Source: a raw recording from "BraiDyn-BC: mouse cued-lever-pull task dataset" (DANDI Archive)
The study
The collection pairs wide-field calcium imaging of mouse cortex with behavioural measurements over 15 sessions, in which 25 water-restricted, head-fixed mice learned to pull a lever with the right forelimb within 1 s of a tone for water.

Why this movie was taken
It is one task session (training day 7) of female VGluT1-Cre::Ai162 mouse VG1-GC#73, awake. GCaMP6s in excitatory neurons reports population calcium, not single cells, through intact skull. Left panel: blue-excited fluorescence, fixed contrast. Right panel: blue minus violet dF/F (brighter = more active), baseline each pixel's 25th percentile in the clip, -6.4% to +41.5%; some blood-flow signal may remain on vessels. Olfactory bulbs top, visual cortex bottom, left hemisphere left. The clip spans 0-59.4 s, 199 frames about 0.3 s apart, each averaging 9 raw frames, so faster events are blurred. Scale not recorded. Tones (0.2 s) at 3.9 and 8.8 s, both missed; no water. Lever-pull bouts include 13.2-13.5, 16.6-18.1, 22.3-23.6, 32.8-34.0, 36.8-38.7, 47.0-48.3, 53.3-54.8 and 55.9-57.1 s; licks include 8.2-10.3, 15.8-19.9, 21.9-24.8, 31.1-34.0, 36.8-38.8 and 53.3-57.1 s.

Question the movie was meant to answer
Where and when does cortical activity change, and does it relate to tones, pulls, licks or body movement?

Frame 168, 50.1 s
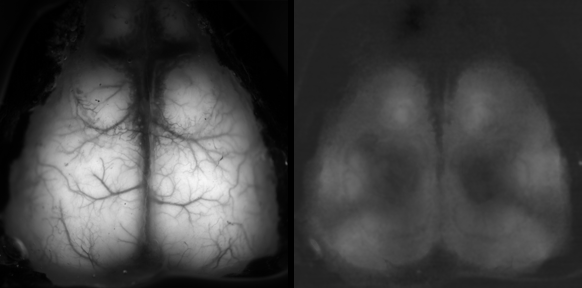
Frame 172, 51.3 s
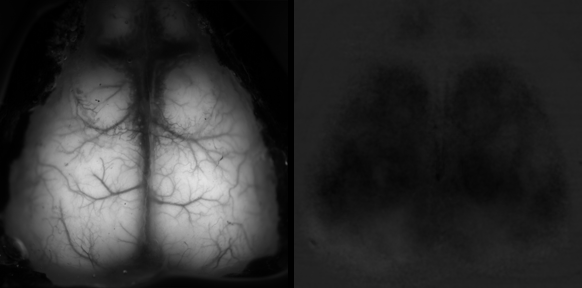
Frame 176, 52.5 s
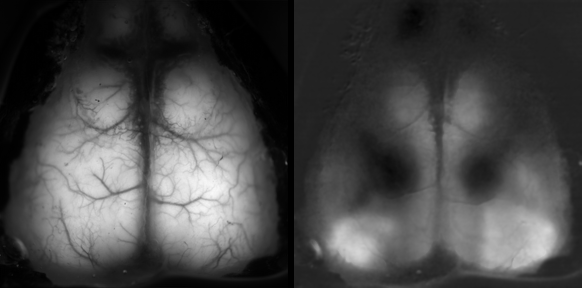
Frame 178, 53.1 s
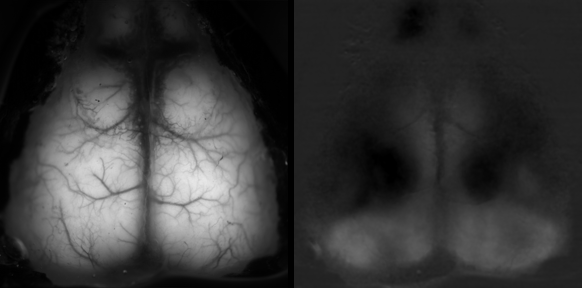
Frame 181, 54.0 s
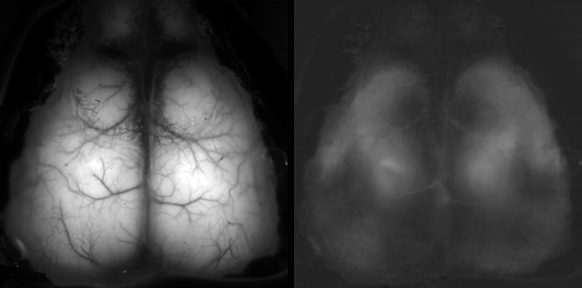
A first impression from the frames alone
Brief, sharply bordered posterior surge with coactive medial frontal foci and no recorded behaviour. At 52.5 s posterior cortex is by far the strongest area. The right side is broadly filled and ends at a straight medial border against retrosplenial cortex, while the left peak is smaller and more lateral. Two round medial frontal foci are active with it, and the central somatosensory patches are at their darkest. By 53.1 s the frontal foci are nearly gone and the posterior signal is much weaker. No tone, pull or lick is recorded and body movement is low. Medial frontal and visual areas are known to be reciprocally connected in mice, so this may be a visual-frontal event (saccade, blink, eyelid opening, stray light or an internally generated event). The left-right mismatch would fit an input that differs between the two visual fields. The cause is inference, and the surge coincides with the largest, though sub-pixel, brain displacement of the clip.

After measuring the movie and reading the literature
Sudden visual-cortex flash, cause unseen, seen again
Once in a one-minute clip, the part of a mouse's cortex that probably handles vision lit up very suddenly on both sides for under a second along with two frontal spots, and a similar lopsided pattern appeared several times in the same mouse eight days earlier; what triggered it, perhaps an eye movement, could not be tested.

The test that matters most, alignment with the eye video, could not be run, so the trigger is unknown. What is seen is one event in this 199-frame clip.

At 52.5 s the back of the cortex flares. In one 0.3 s step the right posterior region goes from 3 to 31% and the left from 12 to 31%, containing the steepest local rise of the minute; both fall to 8-12% by 53.1 s. Two medial frontal spots reach 12-15% and drop to 2%. The right side ends at a straight medial edge, in the same place in all 12 rows sampled. By position this is probably the V1-retrosplenial border.

The first account needs four changes. Left posterior and then frontal signals begin at 51.6-51.9 s, before the right side jumps. The left peak is narrower, not dimmer. The limb patches had their minimum at 51.6 s. An uncued pull with licking follows 0.8 s later.

Artefact is unlikely. The image really shifts about 0.2 pixel, but this yields only about 1% signal. Blue alone carries the event, while the implied violet change is slightly negative. Averaging and scatter blur timing and edges but would not create it. Against a purely visual reading, right posterior signal correlates 0.56 with sideways displacement across the clip, so a linked movement remains possible.

A close repeat occurs in 1 of 5 other movies: the same mouse on day 1 has about four similar events, the best three matching at r 0.88-0.94, right jump larger in 5 of 5 frames. One of these falls at a missed tone and one 1.7 s before a pull. None of that size occurs on day 9. Two other mice show looser or near-global versions, one with equal sides; one mouse has none. Weaker matches (r 0.75-0.84) occur in every movie and are not distinctive. The bias is therefore claimed for this mouse only.

An eye event or dim light fits best, about 50%: V1 neurons respond to saccades even without retinal input (PMC9534749). Against it, the box is dark and shielded, and saccades should be commoner than this. Internally generated activity (PMC6510533) is the main rival; small movement or pull preparation is next, with a general pre-pull rise unsupported. Epileptiform spikes differ in place and symmetry, and the dataset authors report none.

The source text read does not describe this; its figures were not viewable. The ingredients are known. Only the particular sequence and its recurrence in one mouse may be new, and my search was limited.

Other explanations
1. Internally generated visual-frontal co-activation, about 25%. Seen for: left-posterior and frontal build-up from 51.6-51.9 s before the jump; bilateral ongoing activity without body movement is known (PMC6510533). Against: the very abrupt, sharply bordered step. Test needed: eye video; not run.
2. Small body/face movement or preparation of the pull at 53.3 s, about 17%. For: 0.8 s lead (0.9 s in the other mouse, 1.7 s at day-1 frame 179); a real displacement at the event that recurs at day-1 frame 179 (0.16, 0.06 px); correlation of right posterior with sideways displacement 0.56. Circular-shift test 0.9-0.6 s before pulls, uncorrected p. Posterior level: main 0.78, other movies 0.85, 1.00, 0.52 (1 pull), 0.72, 0.08: not raised. Posterior minus limb: main 0.054, then 0.14, 0.033, 0.58, 0.39, 0.99. Template similarity: main 0.038, then 0.40, 0.83, 0.63, 0.15, 0.71. Two of 18 fall below 0.05, about what chance allows, so not supported as a general rule but not excluded for this event.
3. Epileptiform spike of GCaMP6 lines, about 5%. Against: typically antero-lateral, rarely visual, nearly always symmetric, 0.1-0.5 Hz (PMC5604087); dataset authors report none.
4. Motion, blood-flow or stray-light artefact, about 3%. Against: size limit from motion, small negative implied violet change, nearly flat dark corners. Violet was inferred from the 8-bit left panel, not seen; light that only entered blue frames but followed cortical borders is implausible, not tested.

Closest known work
Nearest: PMC9534749 (passages opened): V1 neurons respond to saccades, including with the retina silenced. Same: a possible V1 response without a stimulus. Differs: electrode spikes, no cortex-wide map; here no eye trace, so the match is only a lead.
PMC6510533 (passages opened): ongoing activity is largely bilateral, less so in monocular V1. Same: bilateral visual activity without obvious body movement. Differs: continuous fluctuations, not one isolated bordered surge.
PMC10506534 (passages opened): saccade-responsive neurons across mouse visual areas, also on a grey screen; two-photon single cells.
PMC9631115 (passages opened): medial frontal visual responses after learning a VISUAL-movement association, absent before; here the cue is a tone and a similar pattern is present on day 1.
PMC5604087 (passages opened): epileptiform events; differ in place and symmetry.
PMC9671502 (passages opened): activity before self-paced lever pulls; visual cortex decoded pulls latest.
Left as new: only the particular cortex-wide sequence (frontal/lateral and left posterior first, abrupt right V1-like filling next) and its recurrence in one mouse on 2 of 3 days sampled.

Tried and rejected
Motion artefact as sole cause; violet-shared signal and camera stray light; display saturation in frame 176. Pre-pull surge across movies: 2 of 18 uncorrected p below 0.05, not supported. Frontal spots as a general pull-onset marker: index high near some pulls (50.1, 59.4 s), negative at others (13.2, 40.5 s). Map correlation above 0.75 as a detector: not specific, since small jumps in every movie pass it. Searches for widefield maps of mouse saccades found nothing close and the last was refused by the limit, so absence in print is weakly supported. Not run: eye video, 30 Hz frames, violet stack, atlas overlay, whole-session search, formal null for map similarity.

